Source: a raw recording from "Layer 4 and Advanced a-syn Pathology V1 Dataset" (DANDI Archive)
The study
Alpha-synuclein preformed fibrils, which seed Lewy-like aggregates, were injected into mouse primary visual cortex (V1), and neuronal calcium was imaged there in living mice months later, in layer 4 and at an advanced stage of pathology.

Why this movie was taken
It is one of many runs collected to follow V1 activity after injection, not chosen for what it shows. Live Scnn1a-Cre:GCaMP8s mouse 1157, 3 months after injection; whether it received fibrils or was a control is not stated. The run is labelled DG, read as drifting gratings; stimulus times are not stored. Two-photon imaging of GCaMP8s, targeted mainly to layer 4 excitatory neurons: it brightens when they fire and does not label aggregates. Left: fluorescence at fixed contrast. Right: rise above baseline (dF/F against each pixel's 30th percentile in this clip), black 0% to white +102%; fine speckle is noise, embossed edges are tissue motion. The clip covers 59.6 s in 150 frames, 0.4 s apart, each averaging 4 raw frames (10 Hz), so fast events are blurred. It is an excerpt (raw frames 768-1367 of 1500), rigidly aligned, smoothed and downsized. Scale unknown; the picture may be rotated or mirrored.

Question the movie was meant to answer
Which cells in this field change in calcium signal during the run, when, and are the changes isolated or shared?

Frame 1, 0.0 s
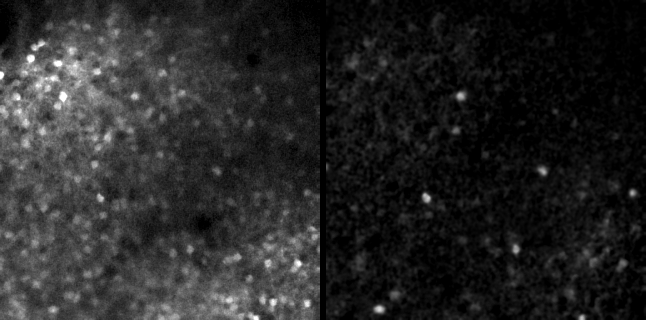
These are excitatory neurons, mostly layer 4, in the primary visual cortex of a living mouse. They receive visual input from the thalamus, amplify it through local recurrent connections and pass it mainly to layer 2/3. When a cell spikes, calcium enters through voltage-gated channels and binds GCaMP8s, which brightens quickly and then fades over a few hundred milliseconds as calcium is cleared, so a 0.4 s frame merges spikes fired close together, and a signal lasting seconds usually means renewed spiking. In mouse V1, neighbouring neurons often prefer different grating orientations, with only weak clustering of similar cells [PMC4974656], so a grating normally recruits a scattered subset. The run asks which cells fire, when, and whether together. Seeded alpha-synuclein could disturb that by altering synapses or excitability, but this animal's treatment is unknown and aggregates are invisible here.

At this moment the population is sparsely active: about ten separate somata stand above their own baselines, most of them far apart, while most of their neighbours stay near rest. Many of the brightest somata, in the dense cluster at one edge, show little rise, so their brightness probably reflects indicator level, focus or steady calcium rather than a current burst. The dark, cell-poor gaps are probably blood vessels or their shadows. One frame cannot say whether the active cells share a stimulus or fire by chance.

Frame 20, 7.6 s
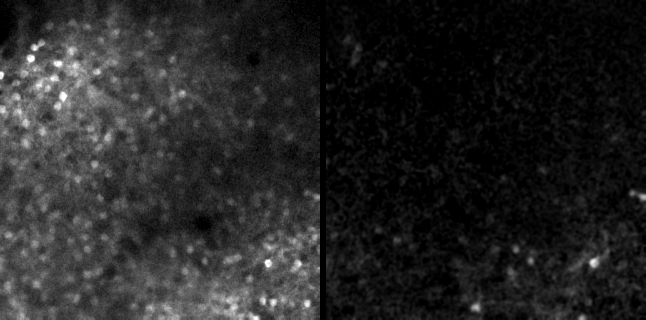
The active set turns over: the neurons raised at the start mostly return towards rest within one to two seconds, and different, still sparse groups rise, mainly in the cell-rich corner beside the dark gap. Fast decay fits calcium clearance after brief bursts. Beneath them the tissue between somata brightens across the whole field twice, by about 12% at 4.4–4.8 s and 16% at 6.8–7.2 s, and sinks below its usual level between. Such brief joint rises suggest common input or a change of state, although slight tissue movement at 4.4 and 6.8 s may add to them.

Cells follow different schedules. The corner neighbours are staggered: one peaks near 4.0 s and is quiet by 5.2 s, while others peak at 4.8 s. The soma at the field edge stays above baseline at every moment, suggesting repeated or sustained firing, and its close neighbour, silent at first, is brightest at 7.2 s. Another soma next to the gap falls to rest by 4.0 s, then rises again from 4.4 s. At 7.2–7.6 s one corner neuron is strongest, with a faint oblique streak on either side, perhaps its calcium-filled dendrites. Changing drive, such as new grating orientations, could produce this turnover, but so could spontaneous activity.

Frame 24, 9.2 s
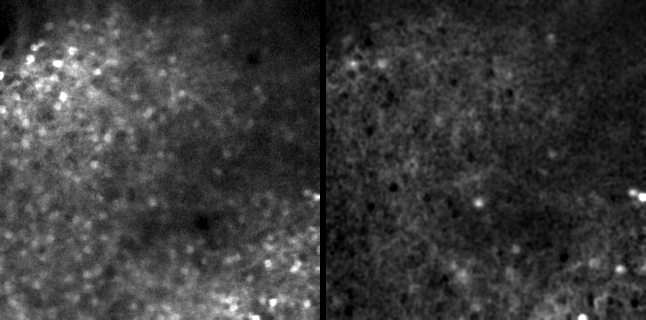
The network goes from a near-silent lull to a widely shared rise. At 8.4 s only a few somata stay faintly above baseline, and the corner neuron that led at 7.6 s is fading. The pair at the field edge dims too, then recovers from 8.8 s and is strongest at 9.2 s. By then the tissue between somata has brightened across most of the field within one or two frames. This neuropil holds dendrites and axons of many labelled cells, so its rise probably reflects shared input or a population-wide state change, such as stimulus onset or arousal.

Few somata join strongly: an isolated one near the dark gap appears abruptly at 9.2 s, with two in the dense cluster and a few in the cell-rich corner. Many others remain as dark holes in the brighter neuropil, so strong somatic firing still looks sparse. However, embossed edges at 8.8 s and rings in the corner indicate tissue movement; a focal shift could create some holes and part of the diffuse rise.

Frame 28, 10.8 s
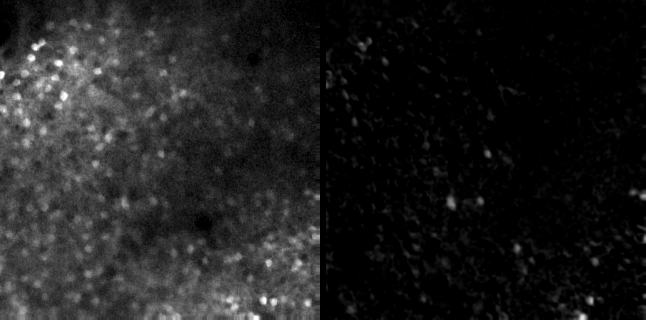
The shared rise is brief: the neuropil stays elevated through 9.6 s, declines over the next two frames, and by 10.8 s is at or below its usual level across nearly the whole field. Such a joint decline suggests that common synaptic drive or a population state is ending, though without stimulus times this cannot be called a grating offset.

Somata do not follow it in lockstep. The isolated neuron near the dark gap peaks around 9.6 s and then fades, and the edge pair also dims. As the neuropil falls, other cells rise: a soma in the labelled area beyond that neuron strengthens by 10.4 s, and the soma beside the gap that had fired earlier flares again, peaking at 10.4 s. A close neighbour of the isolated neuron appears at 10.4 s and strengthens by 10.8 s. From 10.0 s a corner soma also brightens beside an already bright neighbour. These staggered onsets probably reflect different inputs or local recurrent excitation. Aligned slivers in the dense cluster at 10.8 s indicate tissue movement, so small rises there, and part of the final dimming, may not be neural.

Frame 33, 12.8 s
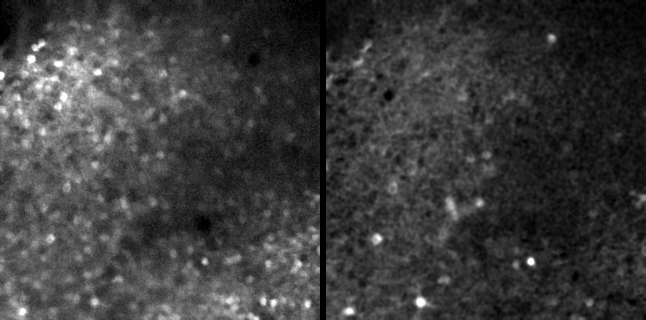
The population leaves its lull and enters another, larger shared rise, this time building in steps. Neuropil is still low at 11.2 s, lifts from 11.6 s, dips slightly at 12.4 s and doubles to about 26% above its usual level at 12.8 s, most clearly across the large labelled area that includes the dense cluster. This suggests renewed common input or a state change.

Different somata lead. A neuron between the dark gap and the cell-rich corner switches on at 11.6 s, before the main neuropil rise, and stays high, suggesting repeated spiking. A distant cell follows, strengthening by 12.0 s. At 12.8 s two others appear abruptly, and one weakly active earlier brightens. Meanwhile the corner somata and field-edge pair fade, while the two neighbours beside the gap persist. Firing therefore remains selective beneath the shared signal. Tissue motion at 12.4 s makes that dip uncertain. The dark hole in the cluster at 12.8 s, when cell outlines are sharp again, is more likely a bright neuron that does not join.

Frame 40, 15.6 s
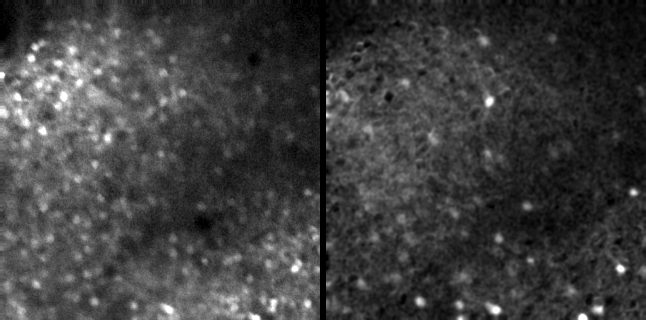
The shared drive does not let go this time: neuropil stays about 20–30% above its usual level from 12.8 through 15.6 s, a plateau of roughly three seconds that spreads to the sparsely labelled region by 14.8 s. Beneath it, activity passes from one scattered set of neurons to another. A neuron in the large labelled area fires a strong, short burst: it brightens abruptly at 13.2 s, is already fading at 13.6 s and is close to its surroundings by 14.8 s. Most of the earlier group also declines, though one soma stays raised throughout. Between 13.6 and 14.8 s, several neurons in and near the cell-rich corner switch on and remain high through 15.6 s, suggesting repeated spiking under shared drive.

Neuropil around the dense cluster peaks near 15.2 s, while somata in the labelled area take turns: one leads at 14.8 s, another flashes at 15.2 s, and a third appears at 15.6 s. The strongest tissue movement so far, at 14.4 s, falls inside the plateau; the animal may have moved or become aroused, but a new grating is also possible. Neuropil was already high before it and outlines are restored by 14.8 s, so the plateau and the corner cells' rise are probably neural. The cluster's dark hole also persists, and is more likely a bright neuron not rising than a motion artefact.

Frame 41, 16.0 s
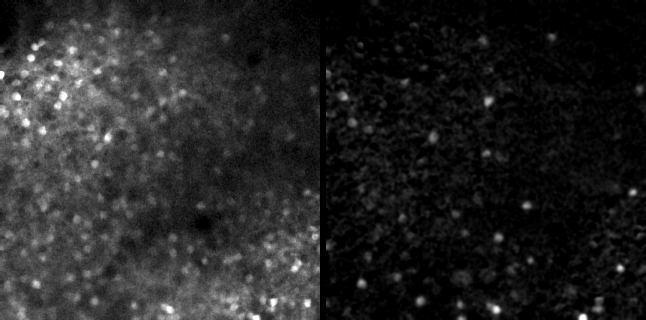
The shared signal collapses within one 0.4 s frame, while many individual neurons stay active. Neuropil drops from about 26% to about 4% above its usual level across nearly the whole field, exposing a scattered set of somata. Common synaptic drive or a population state has probably ended, and GCaMP8s can fade quickly once dendrites and axons stop being driven. Overall cell outlines match almost equally well before and after the step, so tissue movement probably accounts for only a small part of so large and uniform a fall.

The neurons respond unequally. The brightest soma in the large labelled area dims but remains raised, as do its neighbours and several cells near the gap. One corner soma falls sharply beside another that stays bright. A soma at the dense cluster's border emerges, and an isolated one elsewhere strengthens, so some firing outlasts the shared rise. The cluster's dark hole blends into the fallen background, as expected of a neuron that stayed flat while its surroundings rose and fell.

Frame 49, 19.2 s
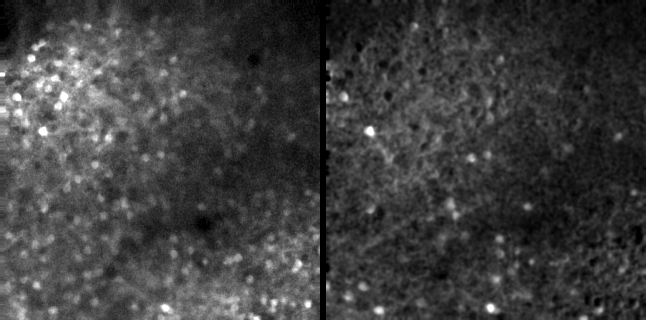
The population falls into its deepest lull so far, then is driven together again. By 17.2 s the neuropil has sunk to nearly a fifth below its usual level, equally in all regions, so even the ordinary background drive seems to have dropped away, and only a few somata stay faintly raised. Their gradual fade over about a second suggests firing slowed and calcium was cleared. Neuropil recovers by 18.0 s, is high across most of the field by 18.8 s and reaches about 26% at 19.2 s, probably from renewed common input or a state change.

Individual neurons join selectively. A soma bordering the dense cluster fires a strong new burst, switching on at 19.2 s; the oblique streak beside it is possibly its calcium-filled dendrite. One cell persists through the lull, and its close neighbour joins by 18.8 s and then overtakes it. The corner group mostly does not return, though a soma near it strengthens from 18.0 s.

Several bright cluster neurons stay dark against the raised neuropil, supporting non-rising cells, but distorted edges at 19.2 s show that motion still contributes.

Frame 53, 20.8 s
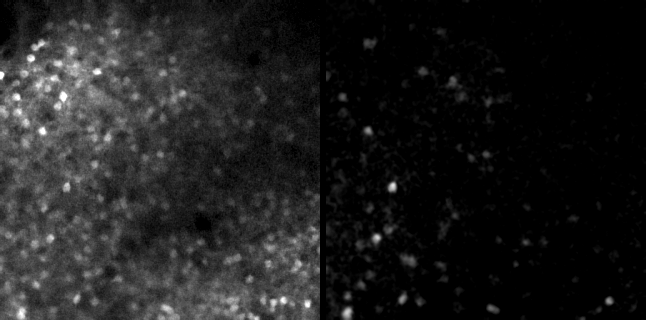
The network's shared drive ends after about a second and a half, while firing passes to other neurons. Neuropil stays high through 20.0 s, then falls to baseline by 20.8 s. At 20.4 s it has dropped to about 5% in the sparsely labelled region but is still 15–20% around the dense cluster and through the rest of the large labelled area, so the decline is not uniform. That could reflect local differences in drive, or uneven tissue movement.

The cluster-border soma stays strong to 20.0 s, then fades gradually as its calcium clears. The streak beside it is largely gone by 19.6 s, so its identity as that cell's dendrite is less certain. Meanwhile the neuron that burst at 13.2 s fires again: it starts weakly at 19.6 s, is strong by 20.0 s, peaks at 20.4 s and stays high at 20.8 s, suggesting repeated spiking. Several others join at 20.0 s, some only briefly, and a distant one strengthens at 20.4 s. These responses outlast the neuropil rise, so they are probably selective firing rather than spillover from it.

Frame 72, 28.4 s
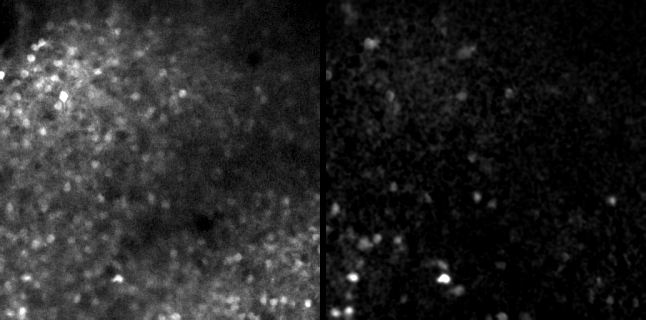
The network first drops into a second deep lull, with neuropil nearly a fifth below its usual level at 21.6 s, then recovers to weak, brief shared rises while a few neurons hold calcium high for seconds. Neuropil lifts by only 5–8% at 22.4 and 23.6 s, by about 15% at 26.4 s and again at 28.0 s, when the large labelled area leads and the corner barely joins. Common drive is therefore weaker than around 13–15 and 19–20 s, and prolonged somatic activity is not tied to it.

One soma switches on at 22.4 s and is still among the brightest at 28.4 s. GCaMP8s clears far faster than that, so it is probably spiking repeatedly, although impaired calcium clearance cannot be excluded. The neuron that led at 20.4–20.8 s does not simply run down: it dims by 21.6 s, brightens again at 22.4–23.6 s, drops by 25.2 s and recovers at 26.0 s before fading, so it probably fires in successive bursts. At the field edge, one soma persists and its close neighbour joins, clearly by 27.2 s.

Several other cells in the labelled area join late. One brightens by 27.2 s and strengthens; another peaks then and fades, so recruitment remains selective.

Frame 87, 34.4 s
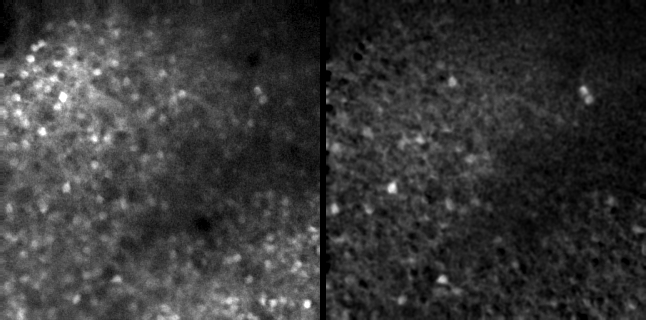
The network is driven together twice more, while individual neurons keep their own timing. Neuropil is near baseline at 29.6 s, lifts at 30.0–30.8 s, reaches about 20% at 31.2 s and has fallen by 32.4 s, then rises again from 33.6 to about 21% at 34.4 s, strongest in the large labelled area. Renewed common input or a change of state is likely, but outlines distorted at 33.6 and especially 34.0 s mean motion adds to the second rise.

The long-active soma stays strong through 32.4 s and then dims steadily, though it is still above baseline at 34.4 s, twelve seconds after it switched on. Its decline fits tapering repetitive firing and weakens the idea of lastingly failed calcium clearance, though a focus shift may contribute. The field-edge pair recovers with the first rise but is nearly silent by 33.6 s, while another edge soma stays high after that rise ends.

At 34.4 s two adjacent neurons in the sparsely labelled region switch on together, perhaps through shared input. The neuron that burst at 13.2 and 20.4 s fires with both rises here: it is active near 31 s, nearly silent at 33.2 s and strong again at 34.0–34.4 s.

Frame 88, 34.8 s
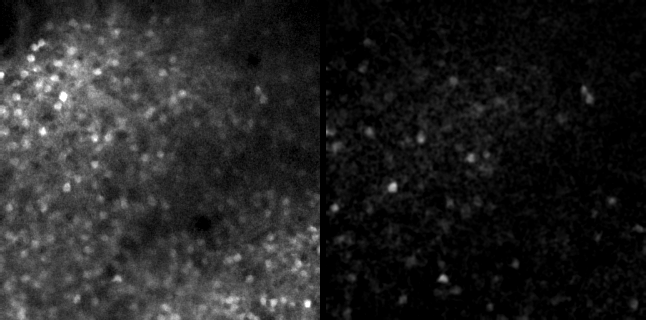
The shared signal collapses within one 0.4 s frame, while a scattered set of neurons stays active, much as at 16.0 s. Neuropil falls to near baseline across the whole field as the distorted cell outlines clear, so the tissue's return to its usual position or focus probably explains part of the drop. The end of common drive may explain the rest, but the two cannot be separated here.

The somata that survive this return are probably truly firing or still clearing calcium. The neuron that strengthened at 34.4 s remains the brightest, only slightly dimmer. The adjacent pair in the sparsely labelled region fades together but stays raised, which supports a real joint response, probably a brief burst. Within the large labelled area, one soma holds its signal or rises slightly as its surroundings darken, suggesting continued spiking, while another dims clearly. Several weaker rises vanish with the neuropil and were probably shared signal or motion.

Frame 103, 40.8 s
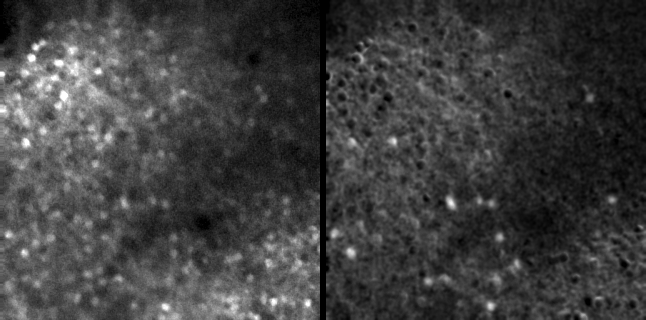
The network settles, then a local group of neurons is recruited before a field-wide rise. Neuropil falls, lifts modestly by about 10% at 36.0–36.4 s and is back slightly below its usual level by 36.8 s; most active somata have faded, leaving a few faintly raised through 37.6 s. In the adjacent pair, one soma fades while the other stays above baseline and brightens again with the 36.0 s lift and by 38.8 s, so the burst was brief in only one of them.

At 38.4 s several somata beside the dark gap and in the labelled area away from the dense cluster rise together, including two close neighbours. Neuropil there rises by about 20%, half as much around the dense cluster, and not at all in the corner or sparsely labelled region, the most local neuropil rise so far. This suggests spatially restricted shared input. Most of these cells stay raised at 40.0 s, probably through repeated spiking, although one has fallen.

From 40.4 s neuropil rises almost everywhere, reaching about 28% at 40.8 s, when a soma near the gap is brightest. Many cluster and corner somata become dark holes as their own fluorescence blurs and dims. A focal shift probably explains much of this, so the holes do not show silenced neurons.

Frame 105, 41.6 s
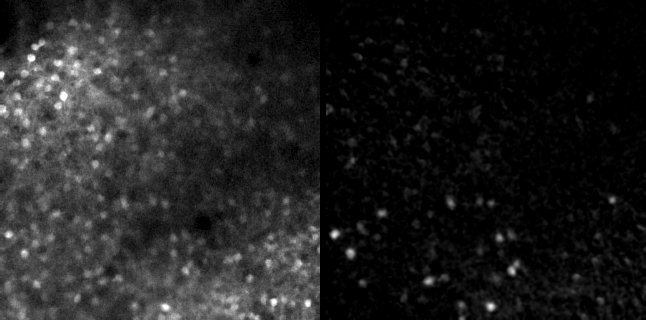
The shared rise ends in two steps, which helps separate neural activity from motion. By 41.2 s the dark holes are gone and the cluster and corner somata look sharp again, supporting a focal shift rather than silenced neurons. Neuropil is lower but still about 16% raised across the field, then drops to baseline by 41.6 s. The part that outlasted the distortion is probably real common drive or a population state now ending, although slight residual defocus is possible.

Selective firing continues beneath it. At the field edge, one soma strengthens sharply by 41.2 s beside a neighbour that was already bright, and both are still raised at 41.6 s. Near the dark gap, one soma flares abruptly at 41.2 s right beside a neighbour that had been active since about 38 s and is now fading, so firing seems to pass from one to the other rather than starting in both. Another cell emerges only at 41.6 s, as the neuropil falls. The soma that led at 40.8 s fades gradually, fitting calcium clearance. One near the dense cluster vanishes by 41.2 s, so its rise was either a brief burst or motion.

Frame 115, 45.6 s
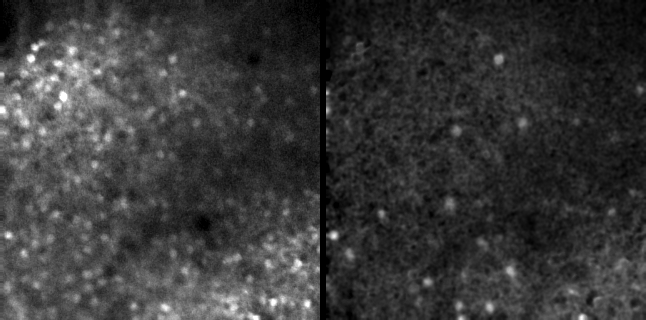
The network passes through two more shared rises while a small set of neurons keeps firing across the lulls between them. Neuropil is near baseline at 42.4 s, lifts by 42.8 s, peaks near 18% at 43.2 s and is back down by 44.4 s. It rises again from 45.2 s to about 21% at 45.6 s, across the whole field. Somata blur and distort most at 45.2 s and are largely restored by 45.6 s, when the neuropil is higher still, so a focal shift alone does not explain this rise.

Two bright somata, one near the dark gap, stay raised throughout. They peak around 42.8–44.0 s, then decline, suggesting repeated spiking that tapers. The gap cell's immediate neighbour, active before it, is nearly silent by 42.4 s, so firing has moved between adjacent cells. Elsewhere, one soma fades as its immediate neighbour rises; both are visible at 42.4 s, making a real handover likelier than one cell displaced by motion. A neuron in the dense cluster builds from 43.2 s, peaks at 44.0 s and is still raised at 44.4 s, after the neuropil has fallen. In the sparsely labelled region, a soma emerging at 42.8 s is active again at 45.6 s.

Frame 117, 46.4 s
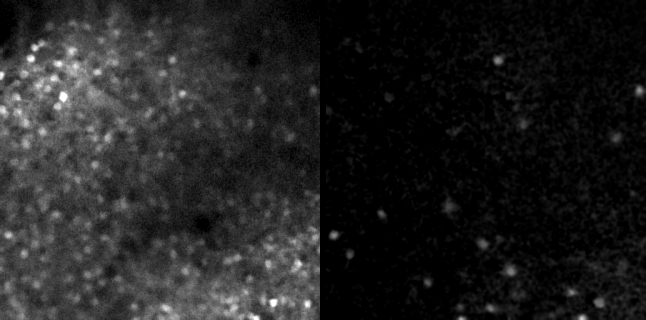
The shared signal drains away over two frames, while a scattered set of neurons keeps or gains activity. Neuropil halves by 46.0 s and is near baseline in most of the field by 46.4 s. It falls first in the large labelled area, dense cluster included, and lingers in the sparsely labelled region, where it is still close to 20% raised at 46.0 s and 7% at 46.4 s. Local input to that side may last longer, but slight residual tissue movement over the cluster means the unevenness need not reflect drive alone.

In the sparsely labelled region, two somata are strong by 46.0 s and stay raised at 46.4 s, suggesting spiking that runs with, and outlasts, the lingering signal there. The bright soma already active there strengthens at 46.0 s and then drops by nearly half. Near the dark gap, one active soma holds much of its signal, while a neuron at the edge of the large labelled area fades sharply within one frame, suggesting either a brief burst or motion. In the cell-rich corner, one soma flashes at 46.0 s and another stands out at 46.4 s, soon after motion had distorted the tissue, so those onsets are uncertain.

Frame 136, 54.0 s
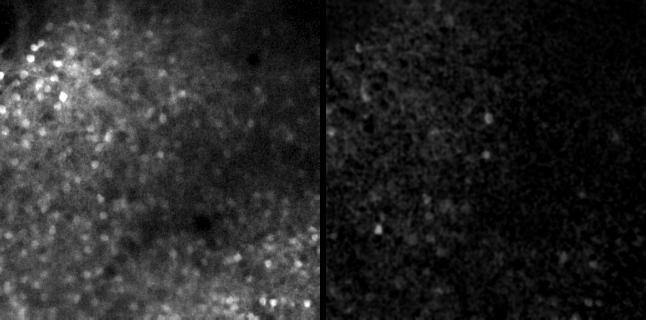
The network settles, then receives a long, fluctuating shared drive whose end is uneven. Neuropil jumps briefly at 46.8 s as outlines blur, is below its usual level at 49.6 s, rises to about 18% across nearly the whole field at 50.4 s and stays 8–15% raised through 52.4 s. At 52.8 s it is near baseline in the sparsely labelled region and cell-rich corner but still about 13% around the dense cluster. That side does not sustain it: by 53.2–53.6 s every region is at or below its usual level, and a new rise begins at 54.0 s, again stronger on the cluster's side. Local differences in drive could produce this pattern, but slivers and crescents beside somata point to uneven tissue movement or focus, which could also contribute.

The neuron near the dark gap stays raised from 46.4 to about 52 s and is nearly gone by 52.8 s, suggesting prolonged spiking that then stops. In the sparsely labelled region, one soma nearly falls silent around 48.8 s and then reactivates by 50.4 s as a second switches on. Both persist at 51.6 s and then fade, probably reflecting shared input. Two neurons at the labelled area's border appear by 52.8 s, dim with the neuropil at 53.2–53.6 s and return at 54.0 s, when a soma deeper in the labelled area also switches on.

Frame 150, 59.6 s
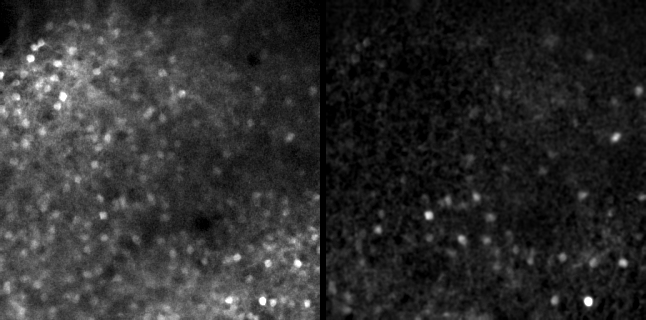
The network ends the clip with activity passing from neurons in the large labelled area to the cell-rich corner and sparsely labelled region. In the labelled area, several somata are active together by 54.8 s, as neuropil rises by about 16%. One fades and recovers by 57.6 s, while another stays raised to the end, suggesting repeated spiking. At the area's border, one soma dims as its close neighbour strengthens by 55.2 s. Both are visible at once, so this is more likely two cells with different timing than displacement.

From 58.4 s a corner neuron fires the strongest response and stays bright at 59.6 s. By 58.8 s neuropil has risen by about 30% on its side and in the sparse region but by only 13% around the cluster, the reverse of 54.0 s, suggesting local drive or a shifting focal tilt. Meanwhile a sparse-region soma strengthens, and several cells beside the dark gap emerge as the neuropil begins to fall.

Overall, strong somatic responses remain selective and staggered, sometimes in small groups, while neuropil rises are widely shared but partly confounded by motion. Part of the shared signal repeats about every 4 s, on the same schedule as in other runs of this dataset, which suits a grating cycle, but no single response can be tied to a particular grating or to pathology here.

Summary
Layer 4 excitatory neurons in visual cortex receive thalamic input, amplify it through recurrent connections and pass it on, mainly to layer 2/3. Spiking admits calcium, which brightens GCaMP8s.

Throughout the minute, a small, changing set of neurons fired while most stayed near baseline. About ten somata were raised at 0.0 s, and largely different sets at 12.8, 28.4, 41.6 and 59.6 s. Some neurons flared within about a second. Others probably spiked repeatedly for many seconds, including one raised from 22.4 to about 35 s and one near the dark gap from 41.2 to about 52 s. Some came back: the neuron that burst at 13.2 s was active again near 20.4, 22.4, 26.4, 31 and 34.4 s.

Beneath this, neuropil (the mesh of dendrites and axons) rose across much of the field again and again, by about 10–30% and usually for one to two seconds, including near 4.8, 6.8, 9.2, 19.6, 26.4, 31.2, 34.4, 40.8, 43.2, 45.6, 50.4 and 58.8 s. The longest rise held from 12.8 to 15.6 s. Lulls followed, deepest at 17.2 and 21.6 s, when neuropil sank nearly a fifth below its usual level. Shared input or changes in arousal probably contributed, but tissue movement accompanied several rises. A few rises were lopsided, confined mostly to the large labelled area at 38.4 s and favouring the corner and sparse side at 58.8 s.

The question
The movie answers this partly. Strong changes were mostly selective: scattered somata, occasionally small groups, rose and fell on their own schedules. The frames at 0.0, 28.4 and 41.6 s show this best, because neuropil was low and cells stood out. Small groups rose close together in the cell-rich corner at 13.6–14.8 s, beside the dark gap and in the nearby labelled area at 38.4 s, and in an adjacent pair at 34.4 s.

Weaker changes were shared: neuropil rose field-wide, as at 12.8 s, and fell almost everywhere by 16.0, 34.8 and 41.6 s. Motion or focus shifts probably exaggerated some of these, but clear rises, as at 12.8, 26.4 and 50.4 s, came with well-aligned tissue. Part of the shared signal repeated every 4 s, as discussed below. Without stimulus times or treatment identity, no single change can be assigned to a grating or to pathology.

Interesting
1. The shared signal kept a faint clock. A 4.0 s component of about 5% above and below the mean, roughly a tenth of the neuropil's variance here, also appears in five other runs from this mouse and three others, aligned with run start in all. A fixed grating cycle is the likeliest cause; in layer 2/3 of V1, neuropil follows gratings more reliably than single neurons do [PMC5519560]. Confidence is good for the shared timing and moderate for the cause, because an equipment rhythm is not excluded, although the component scaled with tissue brightness rather than adding evenly like stray light. Stored stimulus times and a run with a blank screen would test it.

2. Some neurons stayed raised for about ten seconds or more (22.4–35 s, 41.2–52 s), then dimmed. Prolonged spiking could reflect sustained input or raised excitability; slow calcium clearance is less likely, since the same cells later faded. I am confident the signal lasted, but not of its cause. Full-rate deconvolution, targeted electrical recording and comparison of fibril-injected with control mice could test this.

3. Neuropil tended to be high when the tissue was displaced (14.4, 34.0, 40.8 s), yet some signal outlasted the distortion at 41.2 s. Movement or arousal may drive the network as well as shift the tissue. Confidence is moderate to low. Recording running and pupil size alongside a calcium-independent structural label would separate these.

4. Adjacent neurons sometimes fired together and then separated, as in the pair from 34.4 s, of which one stayed active past 38.8 s. Elsewhere firing passed between neighbours, as beside the gap at 41.2 s. They may share input but differ in tuning or recurrent drive. Confidence is moderate for the timing and low for the mechanism. Repeated timed gratings and single-cell optogenetic stimulation could test this.

